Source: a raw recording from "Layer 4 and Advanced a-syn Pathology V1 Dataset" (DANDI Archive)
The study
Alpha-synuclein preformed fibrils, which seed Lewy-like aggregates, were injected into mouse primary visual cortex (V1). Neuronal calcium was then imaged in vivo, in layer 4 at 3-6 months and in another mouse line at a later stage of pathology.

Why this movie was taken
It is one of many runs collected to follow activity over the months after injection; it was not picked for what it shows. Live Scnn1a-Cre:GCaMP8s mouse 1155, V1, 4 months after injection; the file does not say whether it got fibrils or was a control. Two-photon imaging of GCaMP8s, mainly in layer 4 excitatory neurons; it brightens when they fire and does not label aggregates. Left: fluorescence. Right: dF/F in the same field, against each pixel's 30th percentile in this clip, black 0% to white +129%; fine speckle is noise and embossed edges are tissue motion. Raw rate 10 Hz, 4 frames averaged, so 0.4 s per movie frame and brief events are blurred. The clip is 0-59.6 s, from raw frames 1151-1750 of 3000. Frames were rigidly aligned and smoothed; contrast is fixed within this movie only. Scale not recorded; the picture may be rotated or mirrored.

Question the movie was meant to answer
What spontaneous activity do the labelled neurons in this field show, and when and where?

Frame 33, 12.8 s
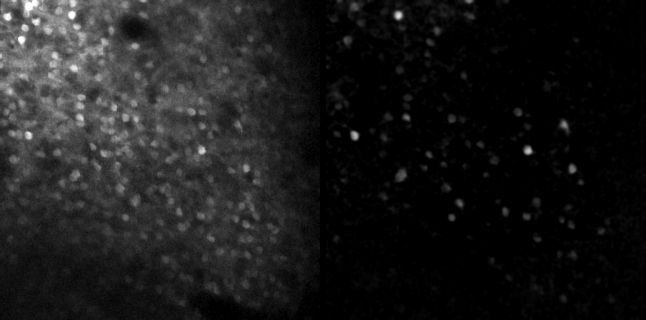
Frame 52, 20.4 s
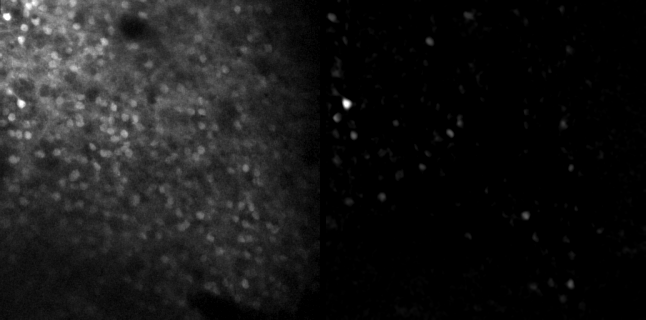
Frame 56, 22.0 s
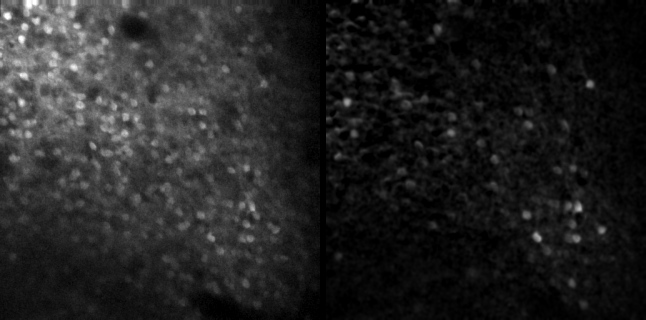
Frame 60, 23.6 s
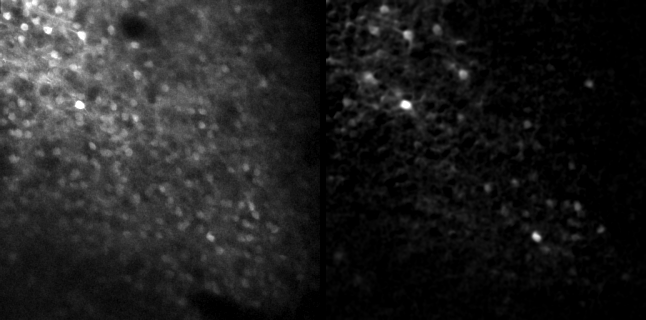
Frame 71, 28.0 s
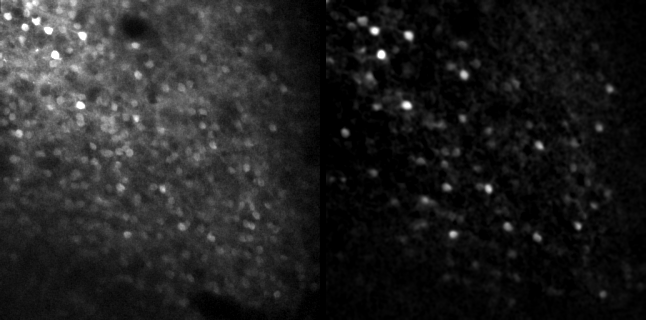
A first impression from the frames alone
Two sets of layer 4 neurons appear to take turns: one set returns after a long absence while the other falls quiet. Seen: several somata raised together at about 12.8-20.4 s reappear at the same positions at about 42-56 s. They include two edge cells (the 13.6 s leader and the 20.4 s leader), a soma just below the large dark gap, another nearer the field corner, and the 6.8 s leader (also raised at 15.2-16.8 and 47.6-54.4 s). In the sampled frames most of them are weak or absent at 23.6-37 s. A different set dominates then: the 0.0 s leader, the strong cell of 8.4-10.8 s and one member of the central pair, all also raised somewhere in 0-11 s. A soma strong at 27-34 s returns at 57.6-59.6 s. The rough pattern is A-B-A-B-A, with changeovers near the 20 s and 38 s lulls and near the 22-24 and 55-57 s movements. The notes list single recurring leaders but not this shared membership. Inference: competing local ensembles or state-dependent subsets. The main alternative is a small lasting depth change that brings different cells into focus. The grouping was made by eye on one minute.

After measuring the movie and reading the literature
Neuron groups swap activity; their return is weak
In one minute of spontaneous activity in mouse visual cortex, the mix of active neurons changed in blocks of roughly 10-15 seconds that opposed one another, but only seven or eight cells of a group came back later, and whether the swaps follow the animal's movement remains unproven.

Two tests this claim needs could not be run: behaviour was not recorded in what is available, and the other four minutes of the run and a z-stack were not supplied. Cause and lasting membership are therefore untested.

The reader saw two sets of layer 4 neurons taking turns. The named cells are real. Several are active at about 12-21 s, silent at 24-37 s and active again at 42-56 s, and others do the opposite. Across 102 active cells, the activity at 23-39 s opposes that before and after. The leading component (29.7% of variance) and the lowest window correlation (-0.62) are beyond all 1,000 shifted versions, and the result survives without the 20 saturated cells and with other neuropil corrections. Counting cells is less impressive: none is shared by 13-21 and 24-37 s (3.3 by chance, p 0.025), but two are shared by 24-37 and 42-55 s, as chance gives (p 0.42).

The return is weak. Seven cells recur in the A epochs (3.3 by shifts, p 0.022), but among unsaturated cells only two (p 0.45), and ranking does not carry over (rho -0.10). Eight B cells recur at 57-60 s (p 0.015; five unsaturated, p 0.006), in a window only 3 s long. The supposed first B epoch at 0-11 s is chance. Entry is staggered over many seconds. A few repeating cells lie on a slow succession of different groups.

Depth change was tested on quiet cells. They remain visible: resting change is under half the active change in 18 of 19 B cells, and blurring by 2 px would have cut contrast by about 44%. Small contrast drops in late-A cells and in 16238834, and block structure in nominally silent tissue, leave room for a minor focal part.

Behavioural state is the likeliest cause, at about even odds. Twenty-two cells follow lagged image jitter and 24 oppose it, about twice chance, and jitter is higher at 24-37 s than at 42-55 s. But 13-21 s is not still, an earlier bout failed to recruit the B set, plain jitter does not predict the component, and the link repeats in two of five other movies. Gaze or light changes would look alike.

Opposed slow activity appears in five of five other movies, marginally in one; significant return in one. Injection status is unknown. The nearest opened paper, PMC8376248, already reports locomotion-positive and -negative cells in spontaneous layer 2/3 activity. What is left is a layer 4 example with weak evidence for returning sets.

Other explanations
1. Lasting depth change, about 5% as main cause: opposed by resting contrast and outlines. For it: silent bright somata and dark spots share the blocks faintly (their PC1 correlates 0.91 and 0.94 with activity PC1), and silent structure correlates 0.948-0.968 between epochs v 0.983-0.989 within; light spread or weak activity also predicts this.

2. Independent cells with long events that look grouped: about 10% for the opposed blocks (0 of 1,000 shifts), about 50% for the return. Three isolated events fall to 1/e in 2-4.4 s, so a minute holds few independent epochs.

3. Gaze or ambient visual input changing with movement, about 20%: predicts staggered, intermingled sets. No eye or screen data.

4. Competing local ensembles, about 10%: opposition fits, interaction is not shown. No clear spatial clustering (mean r 0.067 at 20-40 px, -0.016 below 20 px, 0.029 beyond 160 px).

5. Fibril pathology: not testable, treatment unknown.

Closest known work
Nearest: PMC8376248 (opened at passages). Same: mouse visual cortex, awake, spontaneous activity, recurring ensembles, and a caption (Figure 1 supplement 4) describing cells sorted by locomotion correlation, positive and negative. Different: layer 2/3, measured running, minutes to weeks; passages read do not describe opposed 10-15 s blocks. Left as new: layer 4, and the opposed block timing in one minute.

PMC5030095 (opened at passages): locomotion responses of V1 layers 2/3 and 4, dependent on visual context; excitatory cells largely non-responsive in darkness. This counts against a simple movement account if the screen was dark (unknown). No alternating sets in the passages read.

PMC5289925 (abstract opening only): most V1 neurons have a stable, distinct degree of locomotion modulation.

PMC11015011 (abstract opening only): visually driven 'onsemble' and 'offsemble' cells; evoked.

PMC8643497 (opened at passages): striatal fibrils, somatosensory layer 2/3; raised activity and raised correlation during whisking, not in stationary epochs. No alternating sets in the passages read.

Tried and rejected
- First B epoch at 0-11 s: chance overlap.
- Strict A-B-A-B-A: not supported; a central B block, a weak A return and a weak B return at 57-60 s remain.
- Near-total exclusion by cell count: weakened; by shifts only one of two changeovers is below chance (p 0.025 and 0.42).
- Depth as main cause: rejected. Silent-structure contrast as a clean depth gauge: unusable.
- Rigid shift: PC1 r -0.28 (y), 0.15 (x); neuropil -0.23.
- Display and processing: blocks survive removal of 20 saturated cells and neuropil coefficients 0 and 1. Averaging 4 frames (0.4 s) cannot make 10 s blocks. Per-pixel baseline and per-cell scaling within one clip force some negative correlation between epochs; circular shifts carry the same constraint. Traces came from 8-bit fluorescence with gamma undone, not from the dF/F panel, which was used only to place ROIs. The 60 s excerpt limits recurrence and could favour a chance pattern.
- Spatial separation: A v B positions p 0.73 (x), 0.33 (y).
- Not possible here: full 3000-frame run, z-stack, behaviour.

